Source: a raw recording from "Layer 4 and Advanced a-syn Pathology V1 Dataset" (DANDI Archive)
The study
Alpha-synuclein preformed fibrils, which seed Lewy-like aggregates, were injected into mouse primary visual cortex (V1), and neuronal calcium was imaged there in vivo: in Scnn1a-Cre:GCaMP8s mice 3-6 months after injection and in Thy1-jRGECO1a mice at 11-13 months.

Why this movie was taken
It is one of many runs collected to follow V1 activity after injection; nobody chose it for what it shows. It is a spontaneous activity run in a live Scnn1a-Cre:GCaMP8s mouse, 3 months after injection; the file does not say whether this mouse got fibrils or was a control. Two-photon imaging of GCaMP8s, a calcium indicator mainly in layer 4 excitatory neurons; it brightens when they fire and does not label aggregates. Left: fluorescence, fixed contrast. Right: same field, rise above each pixel's 30th percentile in this clip (dF/F), black 0% to white +45%; fine speckle is noise, embossed edges are tissue motion. Imaged at 10 Hz, 4 raw frames averaged per movie frame (0.4 s); 150 frames, 0-59.6 s, an excerpt (raw frames 2256-2855 of 3000). Frames rigidly aligned and smoothed; bleaching not corrected. Depth and scale not recorded; the view may be rotated or mirrored.

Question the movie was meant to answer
During a spontaneous run, which cells in this field change in calcium signal, if any, when, how often, and are the changes isolated or shared?

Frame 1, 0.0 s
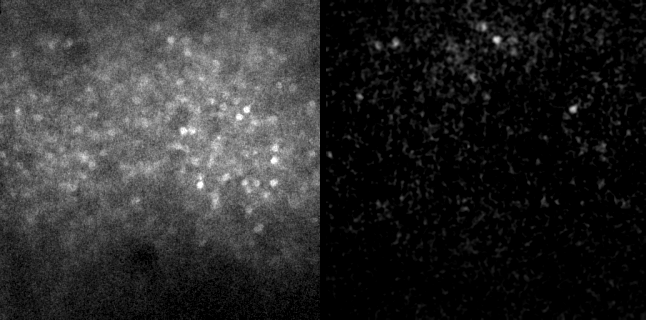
Layer 4 excitatory neurons of primary visual cortex are being followed in a live mouse through GCaMP8s. These cells normally receive visual input from the thalamus and pass it to other cortical layers, but they also excite one another, so they fire without a stimulus. Spikes open voltage-gated calcium channels; calcium binds the indicator, which brightens quickly and fades over a few hundred milliseconds or more as calcium is cleared. Each 0.4 s frame therefore reports a burst or summed spikes rather than single spikes. The run asks whether spontaneous firing is sparse or shared. Seeded alpha-synuclein could alter that balance, but this animal's treatment is unknown and aggregates are not labelled.

At the start the network is mostly quiet, with a handful of cells above their own baseline. In a pair of bright somata in the upper-right part of the labelled area, one cell is clearly active while its equally bright partner is not, so resting brightness probably reflects indicator level or resting calcium more than current firing. Several other somata are raised along the upper part of the field, amid a faint haze that may be neuropil activity, though noise or slight bleaching could contribute. The dark lower region gives little signal, perhaps from weak expression or an overlying vessel, so silence there cannot be judged.

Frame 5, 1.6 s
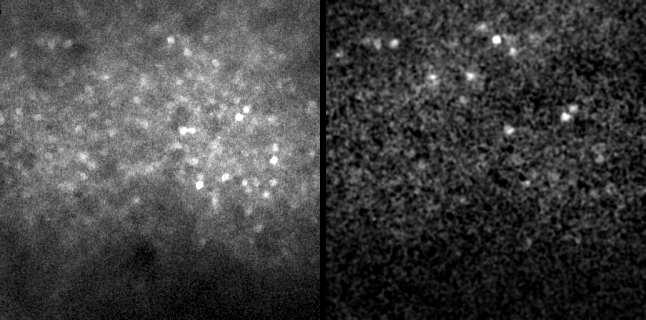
More layer 4 neurons join in over these 1.6 s, staggered rather than in one synchronous burst. In the upper part of the field, one soma brightens clearly by 1.2 s and stays up, and another to its side becomes distinct at 1.6 s. In the upper-right pair, the quiet partner of the active soma rises from 0.8 to 1.2 s and by 1.6 s outshines it, while one cell of a second bright pair, near the middle of the field, climbs from 1.2 s. A strong upper soma stays raised throughout, which suggests repeated firing or calcium that has not yet cleared.

A faint rise also spreads across the labelled tissue, strongest in the upper part. This probably reflects shared activity in dendrites and axons, with inputs lifting many cells slightly while only some fire strongly. The resting pattern of somata stays in place and equally distinct, so movement is not needed to explain it, although a small change in focus depth cannot be excluded. The order of onsets does not show that one cell drove the next; common input would fit equally well.

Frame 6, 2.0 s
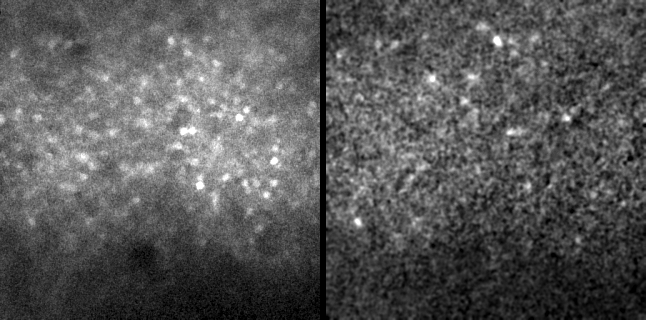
A layer 4 neuron near the lower left edge of the labelled area, at baseline at 1.6 s, becomes one of the strongest signals in the field by 2.0 s. A jump this large, confined to one soma within one frame, is best explained by a short burst of spikes. Its closest neighbours do not rise with it to anything like the same degree, so this event looks isolated.

Meanwhile the active set turns over. The strong upper soma stays raised and another upper cell sharpens, but both cells of the upper-right pair dim, as does a soma toward the upper left, probably because firing has slowed and calcium is being cleared.

The diffuse rise seen earlier strengthens to roughly 15% above the resting level, most on the left and upper middle of the field. Such a regional change suits shared input to the neuropil. The tissue moves sideways by only a small fraction of a soma's width and the somata stay distinct, so movement explains the embossed edges better than it explains the rise.

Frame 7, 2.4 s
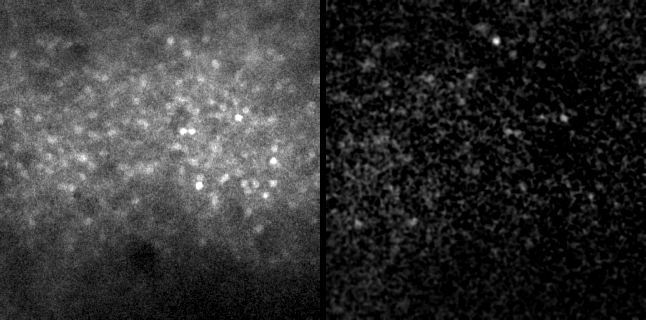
The layer 4 population falls back toward baseline, and only one neuron stays strongly raised: the upper soma that has been active since the start. It still stands far above its surroundings, so renewed firing probably keeps refilling its calcium. The lower-left neuron that burst at 2.0 s is already faint, as expected if firing stopped and calcium was cleared within a few hundred milliseconds. The bright upper-left soma fades similarly, while the upper-right pair's second cell and one cell of the central pair keep small residual signals.

The diffuse rise collapses within one frame, and the poorly labelled lower region falls in proportion with the rest. Somata shift only slightly and keep their resting contrast, so the change is mainly in the haze between them. That fits shared neuropil input switching off, which in other work on mouse V1 rises and falls coherently over at least 200 micrometres [PMC5519560]. A small change of focus depth remains possible but leaves no clear trace here.

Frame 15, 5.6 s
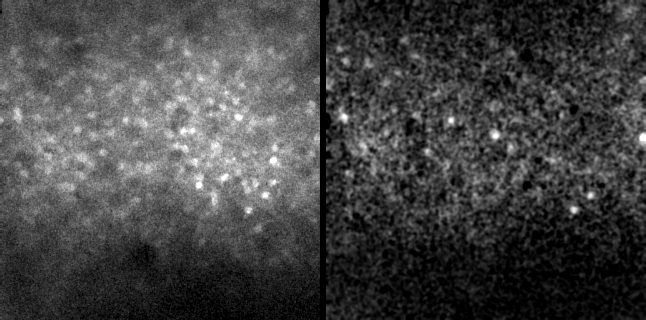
Firing in layer 4 now becomes shared, but locally. After the network falls almost silent at 2.8 s, five somata in the left part of the field are strongly raised together at 4.0 s. They remain so at 4.4 s, two are still strong at 4.8 s, and all have nearly faded by 5.6 s, while most of the field stays near baseline. Neighbouring cells that receive common thalamic input, or excite one another, could burst together like this; 0.4 s frames cannot show who led. Brain movement smears the tissue at 3.6 s, just before, and its effect lingers to 4.4 s, but compact somata that outlast it are hard to explain by motion alone.

Activity then passes to other cells: a central soma and a lower-right pair rise by 5.2 s. Somata at both side edges and one left-central cell become strong only at 5.6 s, amid a renewed diffuse rise. The tissue has settled by then, so these late changes are probably calcium rather than movement. The persistently active upper soma had already faded across the movement at 3.6 s, so its loss could be either silence or displacement.

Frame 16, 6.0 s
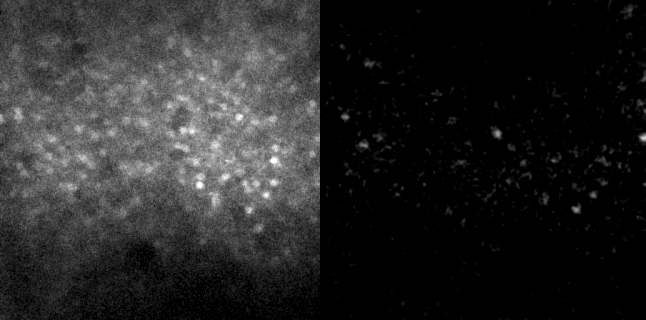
Only a few layer 4 neurons keep a calcium signal clearly above their surroundings at 6.0 s: the central soma, the soma at the right edge and the brighter cell of the lower-right pair. All were raised at 5.6 s, so they probably carry calcium left from those bursts or are still firing weakly. They outlast the diffuse rise, which supports real firing at the right edge. The left-edge soma and the pair's second cell fade to weak signals, and the active soma beside the central one is almost lost. A left-side soma now stands out modestly, but it was already faintly raised.

Nearly the whole field, including the poorly labelled lower region, drops to or below its own baseline in one frame. The somata move only a small fraction of their width and stand out slightly better as the haze between them falls. A quick loss of shared neuropil activity fits that, whereas a change of focus should have blurred or replaced some of the cells; a small one cannot be ruled out.

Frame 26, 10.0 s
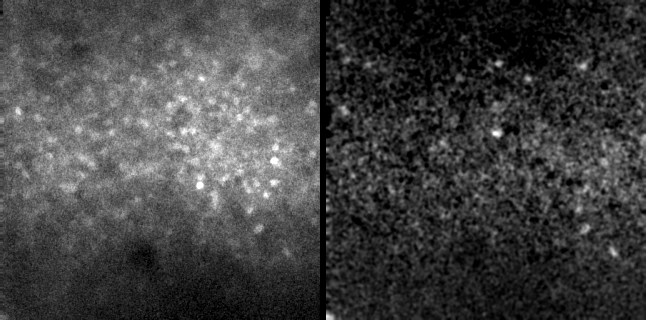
One central layer 4 neuron now dominates the network. Its calcium climbs from a modest signal at 6.0 s to the strongest in the field by 6.8 s and stays high through 8.8 s. GCaMP8s would normally dim noticeably over two seconds of silence, so the cell is probably firing repeatedly; its near neighbours stay close to baseline. It dips at 9.2 s, but the whole field falls then too, so that may not be a real pause. The right-edge and lower-right somata fade by about 8 s, consistent with calcium clearance.

Three separate upper somata join: all are near baseline at 8.0 s, appear in the same frame at 8.4 s and are distinct by 8.8 s. They outlast the diffuse drop at 9.2 s, so they may share excitatory input. The tissue is slightly displaced just as they appear, at 8.4 and 8.8 s, but it has moved back by 9.2 s while they remain, which favours real firing.

Two lower-right somata and one near the left edge stand out at 10.0 s, amid a broad rise reaching even poorly labelled tissue. The rise could be shared neuropil activity, but this frame alone cannot separate that from a small axial movement.

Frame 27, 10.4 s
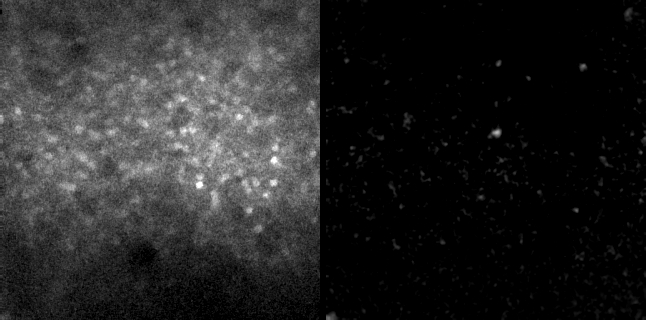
The central layer 4 neuron stays the strongest signal in the field as the rest of the network drops towards or below baseline, so its calcium is still raised, though less than at 10.0 s. Continued weak firing or calcium left from its recent spikes could account for that. Two of the three upper somata also remain distinct, and the third is barely visible. These cells have now outlasted a second field-wide dip after the one at 9.2 s, which strengthens the case for real firing.

The two lower-right somata and the left-edge soma lose their signals within this single frame, along with the haze around them, even in the poorly labelled region. The resting somata stay in place and, if anything, stand out better as the haze goes. That is what a shared neuropil signal switching off would do while brief firing in those three cells ends and their calcium clears; a change in focus depth is not needed, though a small one would be hard to see. Those late events therefore remain uncertain rather than dismissed.

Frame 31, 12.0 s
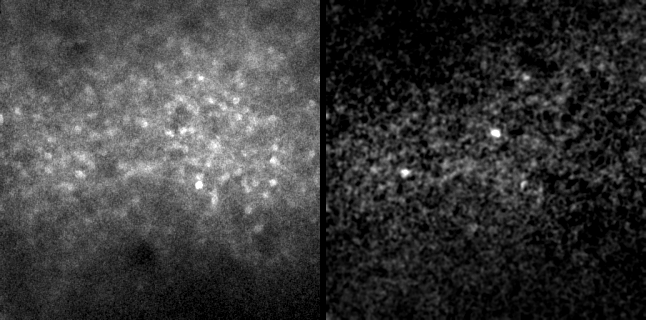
One central layer 4 neuron keeps its calcium raised while almost all the others rest at or below baseline from 10.8 to 11.6 s. It weakens slightly, then strengthens at 11.6 s, before the surrounding tissue rises, so renewed firing is likelier than calcium left from the earlier spikes. The two upper somata that had outlasted the earlier dips fade by 11.2 s, consistent with calcium clearance after firing stops.

A left-side neuron, barely above baseline at 11.2 and 11.6 s, jumps at 12.0 s to nearly match the central cell, while its neighbours do not. That compact, single-cell rise probably reports a spike burst, separate from the central cell's long activity. The third of the earlier upper somata is raised again in the same frame.

A diffuse rise also appears at 12.0 s, even in poorly labelled tissue, and the tissue shifts slightly sideways. The somata keep nearly their usual contrast, so shared neuropil activity is a reasonable cause, but with movement in the same frame the two cannot be separated. The crescent along the brightest lower soma may be a motion edge, so firing there is not yet clear.

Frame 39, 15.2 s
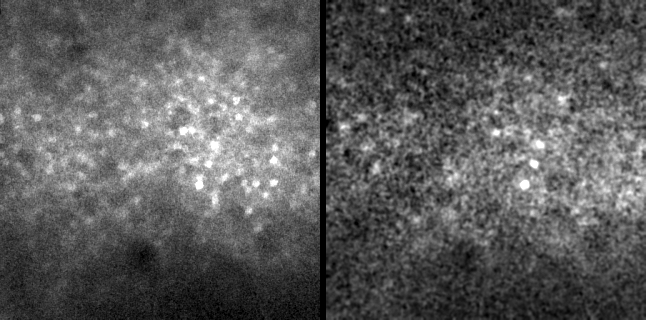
The layer 4 network turns over again: the long-active central neuron winds down, and by 15.2 s the strongest firing has probably passed to three somata beside and below it. The central cell is still strong at 13.2 s, then drops to a faint signal at 14.0 s. The whole field dips then too, but its decline was already under way at 13.6 s, so slower firing and calcium clearance are likely; it recovers only modestly afterwards. The left-side neuron stays raised to 12.8 s and is weak by 13.2 s, as expected after a short burst, and the upper soma that returned at 12.0 s is strongest at 12.8-13.2 s.

The brightest lower soma is not new at 15.2 s. It is raised across its whole body at 12.4-13.2 s, so it is probably firing then, dips at 14.0 s and climbs again from 14.4 s. The two cells between it and the central cluster follow at 14.8 s, and all three are strongest at 15.2 s. Overlapping recruitment from common input or mutual excitation would fit, with the lower cell leading by about one frame. A diffuse rise accompanies them, much stronger in the lower middle and right than at the upper left. That patchiness suits local neuropil activity, and the tissue hardly moves.

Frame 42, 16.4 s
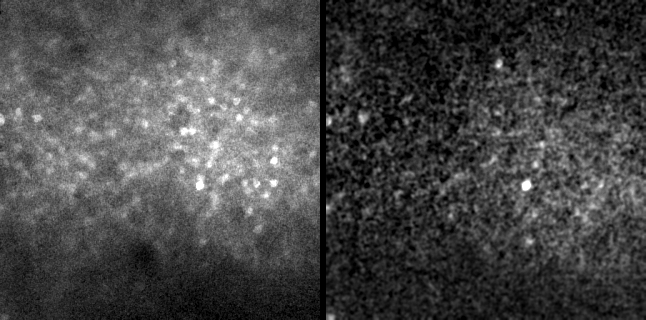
The three layer 4 neurons that were recruited together now part ways. The brightest lower soma keeps its calcium high through 16.4 s, while the two between it and the central cluster stay above their surroundings to 16.0 s and weaken at 16.4 s. Those two probably fired more briefly and are clearing calcium; the lower cell is probably still firing, although its signal is at the display ceiling, so a slow decline could be hidden. Overlapping onsets with unequal duration suggest common excitation that each cell sustained differently.

A separate upper neuron, at baseline at 15.2 s, appears at 15.6 s and stays raised. A left-side soma is clearest at 16.0 s and slightly weaker at 16.4 s. Both hold up as the background falls, which supports real, staggered firing.

The diffuse rise fades over about a second rather than collapsing in one frame, and stays strongest in the lower right. That pace and patchiness suit waning neuropil activity. Poorly labelled tissue dims too, but the somata stay in register and equally distinct, so movement has little support here.

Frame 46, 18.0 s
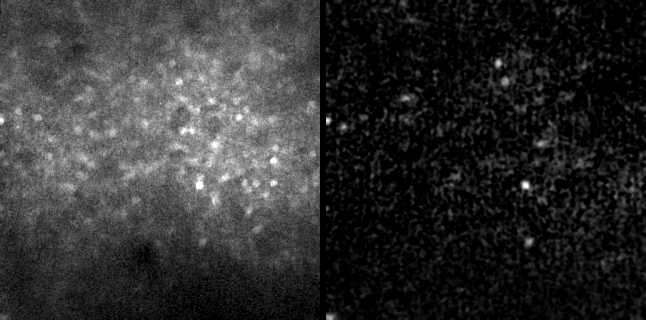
One lower layer 4 neuron keeps its calcium high for nearly three seconds after the 15.2 s burst, probably by firing repeatedly. It stays at the display ceiling through 17.6 s and dims slightly only at 18.0 s, when the whole field falls, so its firing has not clearly slowed.

Other cells join at different times. A soma below it, at the border of the poorly labelled region, is faint at 16.4 s, strongest around 17.2 s, then declines, as a short burst followed by calcium clearance would. An upper soma to one side flares at 17.2 s and is nearly gone by 18.0 s, while the left-side soma from 16.0 s has weakened by 16.8 s.

The field-wide drop at 18.0 s includes poorly labelled tissue, but the somata neither move nor lose contrast, so a waning of shared neuropil signal fits better than a focus change. The earlier upper soma had weakened by 17.6 s yet stands out again, with a neighbour below it; renewed firing, or simply less haze around them, could explain both. A left-edge soma persists throughout. Activity remains sparse and staggered.

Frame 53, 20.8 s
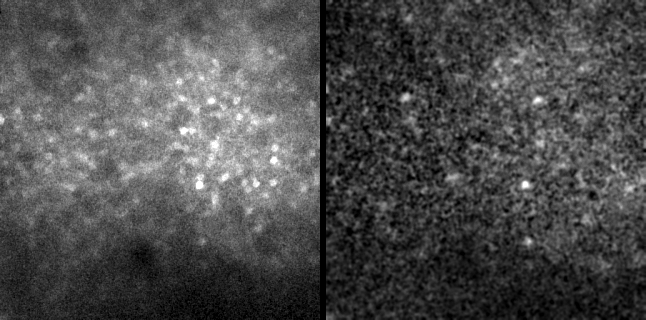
The lower layer 4 neuron active since 15.2 s keeps its calcium raised to 20.8 s. It weakens at 19.2 s and is nearly lost at 19.6 s, when almost the whole field dims, and is bright again by 20.0 s. More than five seconds of signal far outlasts clearance from one burst, so repeated firing is likely, with at most a brief pause.

Around it the active set changes. The upper soma and the weaker neighbour below it fade after 18.8 s and are nearly lost by 20.0 s, probably as firing stops. Two other upper somata are then raised together: one fades by 20.4 s, while the other strengthens and persists, suggesting a brief shared drive that only one cell sustains. The left-edge soma's long signal also drops out at 19.6-20.0 s.

At 20.8 s the soma bordering the poorly labelled region and an upper-left soma return after both had faded, consistent with renewed spiking. A diffuse rise that began on the right now spans most of the field. It spreads without visible displacement of the somata, as neuropil activity would, though its origin is not established.

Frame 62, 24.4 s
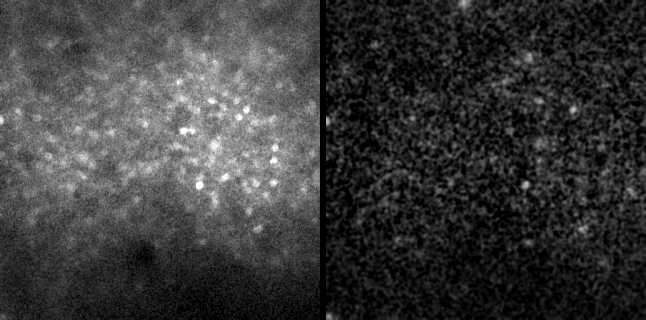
A tight group of upper layer 4 neurons fires together, briefly. The somata are faintly raised at 22.0 s and about five stand out at 22.4 s, as the surrounding background is already falling, so a general focus change explains them poorly. One is the upper soma active since about 20 s, and another is the cell of the upper-right bright pair that was active at the start. By 23.2 s most have faded, consistent with one short burst driven by common input or mutual excitation. Both of those members are raised again at 24.0 s, and the upper-right cell stays distinct at 24.4 s, probably from renewed firing.

Other cells follow their own timing. The left-edge soma is active again by 21.6 s, a cell of the central bright pair rises from 22.4 s and is strongest at 23.2 s. The lower-left soma that burst alone at 2.0 s flares again, also without its neighbours, from 22.8 to 23.6 s and is weaker by 24.0 s.

The long-active lower neuron stays at the display ceiling through 23.6 s, then dims at 24.0 and 24.4 s. The field as a whole falls only a little meanwhile and the somata stay in place, so its firing is probably slowing.

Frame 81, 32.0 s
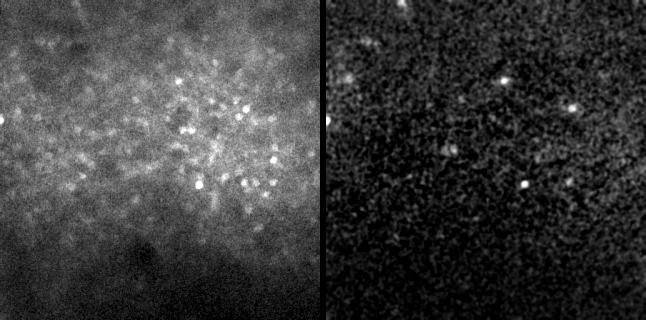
The lower layer 4 neuron fires strongly again after a partial lull, and a small set of other cells becomes active for seconds at a time. Its calcium is reduced from 24.4 s, lowest at 26.0 s, but mostly stays above its surroundings, so its firing probably slowed rather than stopped. It is back at the display ceiling by 28.4 s and stays bright at 29.2 s as the surrounding tissue darkens, so renewed spiking fits better than a focus change. It remains strong at 32.0 s. The soma bordering the poorly labelled region, which had joined it around 17 s, rises with it at 28.4 s.

The left-edge soma fades at 26.8-27.6 s and recovers strongly from 28.8 s. An upper soma appears by 27.6 s and is brightest around 32.0 s, while a lower-right cell peaks around 30.4 s and then weakens. These overlapping but unequal time courses could reflect loosely shared excitation, without a single synchronous burst.

Other events are brief. One of the five left-side somata from 4.0 s stands out at 25.6 s, and a different left-side cell at 30.8-31.6 s. Two adjacent left-central cells rise together at 31.2 s and are already fading at 32.0 s, when the active cell of the upper-right pair jumps up. The field dips modestly around 26.4 s with the somata undisturbed, so the quiet then is probably real.

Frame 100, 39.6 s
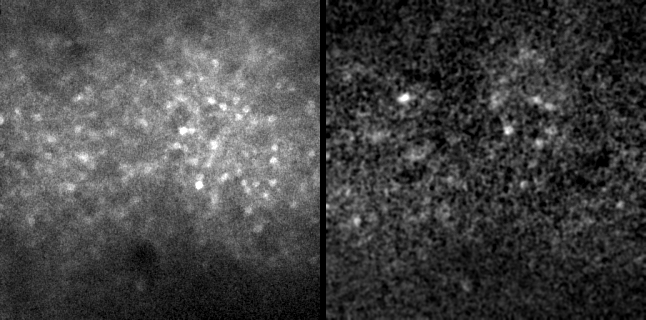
The layer 4 network changes its active cells almost completely. The lower neuron, the upper soma and the upper-right soma, all strong at 32.0 s, are lost or barely visible by 33.2 s. They stay quiet when the field recovers, so they probably did stop firing and clear calcium. The left-edge soma outlasts them to 33.6 s, drops out, and is strong again from 36.4 to 37.6 s.

At 34.4 s almost every part of the field is below baseline, poorly labelled tissue included. The fall takes about two seconds, and the resting somata stay sharp and in place, so a lull in shared neuropil activity is likelier than movement.

Recovery starts on the left at 34.8 s, while the upper right stays low until about 38 s; several left-side somata are weakly raised at 37.2 s. One cell of the central pair follows by 38.4 s, and the lower-left soma that burst at 2.0 and 22.8 s fires again at 38.8 s. An upper-left neuron, also active around 21 s, climbs from 38.4 s and is at the display ceiling from 39.2 s, probably a spike burst. Several upper-central somata and a local haze rise by 39.2-39.6 s too, which suggests shared excitation reaching neuropil.

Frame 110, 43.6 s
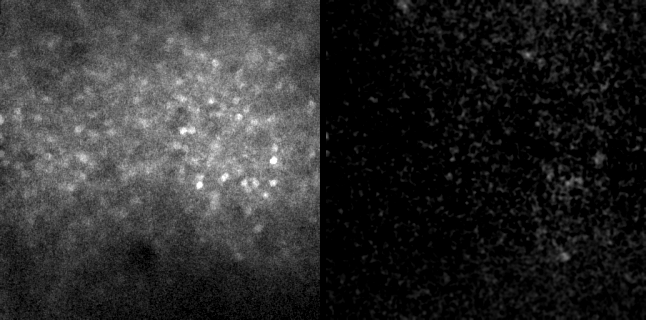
The layer 4 network winds down from its 39.6 s activity, with cells dropping out at different times. The upper-left neuron keeps its calcium high through 41.2 s, weakens by 41.6 s and is almost lost by 42.4 s, as expected when firing stops and calcium is cleared. The active cell of the central pair fades at 40.4 s and is strong again at 40.8 s, so renewed firing probably explains its return. The left-edge soma rises again by 40.4 s and stays raised through 41.6 s, which favours real spiking, although sideways movement could expose more of a cell at the border. A lower-right soma, weakly raised since before 39.6 s, peaks at 40.8 s and fades, and a left-side cell beside the one seen at 12.0 s rises briefly at 41.2 s.

A patchy haze among the left-central cells lingers to 42.4 s, probably neuropil or out-of-focus neurons.

At 43.6 s the left and middle fall below baseline, while a few right-side somata stay faintly raised and neither the right side nor the poorly labelled region drops much. The somata stay in place and equally distinct, so a quieter left side is likelier than a focus change.

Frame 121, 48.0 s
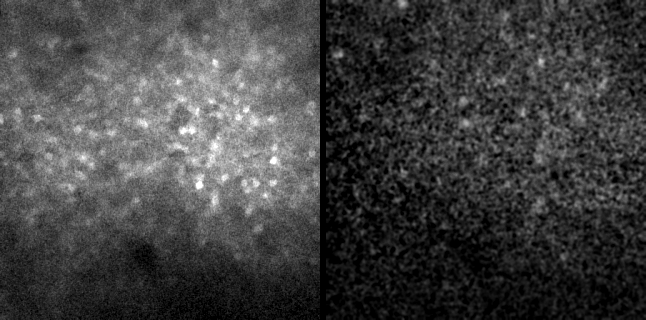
Two layer 4 neurons on the right fire in the same frame. One is the cell of the upper-right bright pair seen at the start, in the 22.4 s group and at 32.0 s. It is at baseline at 44.4 s, at the display ceiling by 44.8 s and still strong at 46.8 s. A soma a few cell widths away, faint at 44.4 s, jumps with it at 44.8 s but is much weaker by 45.6 s. The rises are compact and precede the diffuse rise at 45.6 s, so spike bursts are the best explanation, and the common onset suggests shared input that one cell sustained longer. The bright cell's immediate partner in the pair stays quiet, so proximity alone does not decide who joins. The left-side neuron that burst at 12.0 s is also weakly raised at 44.8-45.2 s.

The lower-left soma active at 2.0, 22.8 and 38.8 s rises modestly from 45.6 to 46.4 s, separate from that burst.

At 47.2 s nearly the whole field falls below baseline with the somata in place and distinct, yet the bursting cell remains faintly visible. It stays near baseline when the field brightens at 48.0 s, consistent with calcium clearance. The weak upper and left-central somata at 48.0 s sit within that diffuse rise, so their own firing is less certain.

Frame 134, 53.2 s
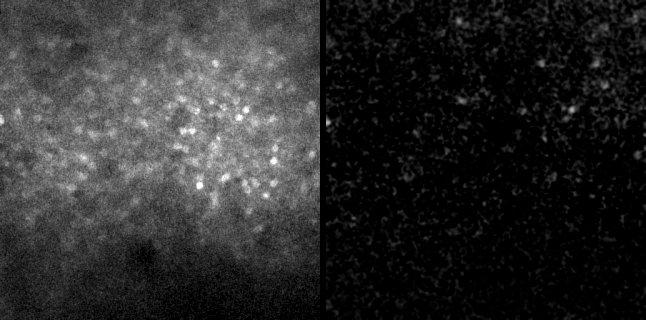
Two widely separated layer 4 neurons fire strongly over overlapping seconds, and a group on the right joins them. The left-side neuron that burst at 12.0 s, faint at 48.4-48.8 s, is near the display ceiling from 49.6 to 52.0 s. An upper soma, weak at 48.8 s, climbs alongside it, at most about a frame later, and is brightest from 50.0 to 51.6 s. Signals this long suggest repeated spiking. Such parallel climbs in distant cells are compatible with a common slow drive, though one coincidence could be chance. Both weaken by 52.4 s, so slower firing and calcium clearance are likely.

The lower-right cell that peaked around 30.4 s flares at 50.4 s, and the lower neuron that fired for so long earlier reappears briefly at 51.6 s. At 50.8 s the active cell of the upper-right pair, a left-central soma and the second cell of the central pair are strong in the same frame. The upper-right cell stays raised within a local haze to 52.4 s, with nearby somata including its companion from 44.8 s. That pattern suits shared local excitation reaching neuropil.

At 53.2 s the tissue dims by only a few per cent without loss of the soma pattern, so the burst is probably ending. A few upper-right somata still show residual calcium, while a left-edge soma appears, though movement at the border could have exposed it.

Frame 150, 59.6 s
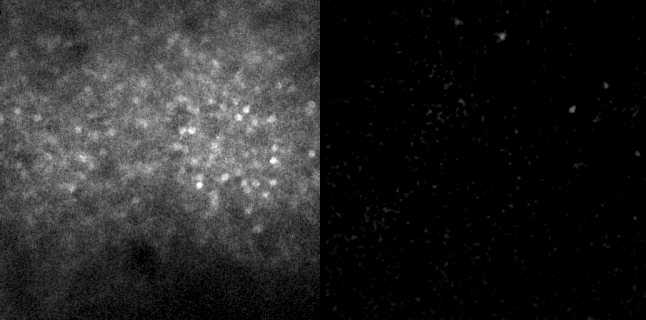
The active cell of the upper-right bright pair fires most strongly as the clip ends. It carries a modest signal at 53.2 s, is nearly lost at 54.0 s, returns at 55.2 s, is bright at 55.6 s, weakens at 56.0-56.4 s and reaches its peak at 57.6 s. Its adjacent partner does not follow, so fresh spike bursts in one cell fit better than refocusing. It declines to 58.4 s, brightens again at 58.8 s and is a residual at 59.6 s, as calcium clears. The nearby soma that fired with it at 44.8 s rises again around 57.2 and 58.8 s, so these two cells, unlike the adjacent pair, repeatedly become active together.

An upper soma and a lower-right one are raised at 54.4-55.2 s, and a left-central soma joins at 55.2 s. All weaken by 56.4 s, perhaps after shared input, as a modest diffuse rise comes and goes with them.

At 59.6 s nearly the whole field falls while a faint upper soma appears, possibly new firing. Over the clip, firing of somata is mostly sparse and staggered, with occasional local groups. The repeated field-wide rises and falls mostly leave the soma pattern intact, so they could be shared neuropil activity, but no burst of most somata together is seen.

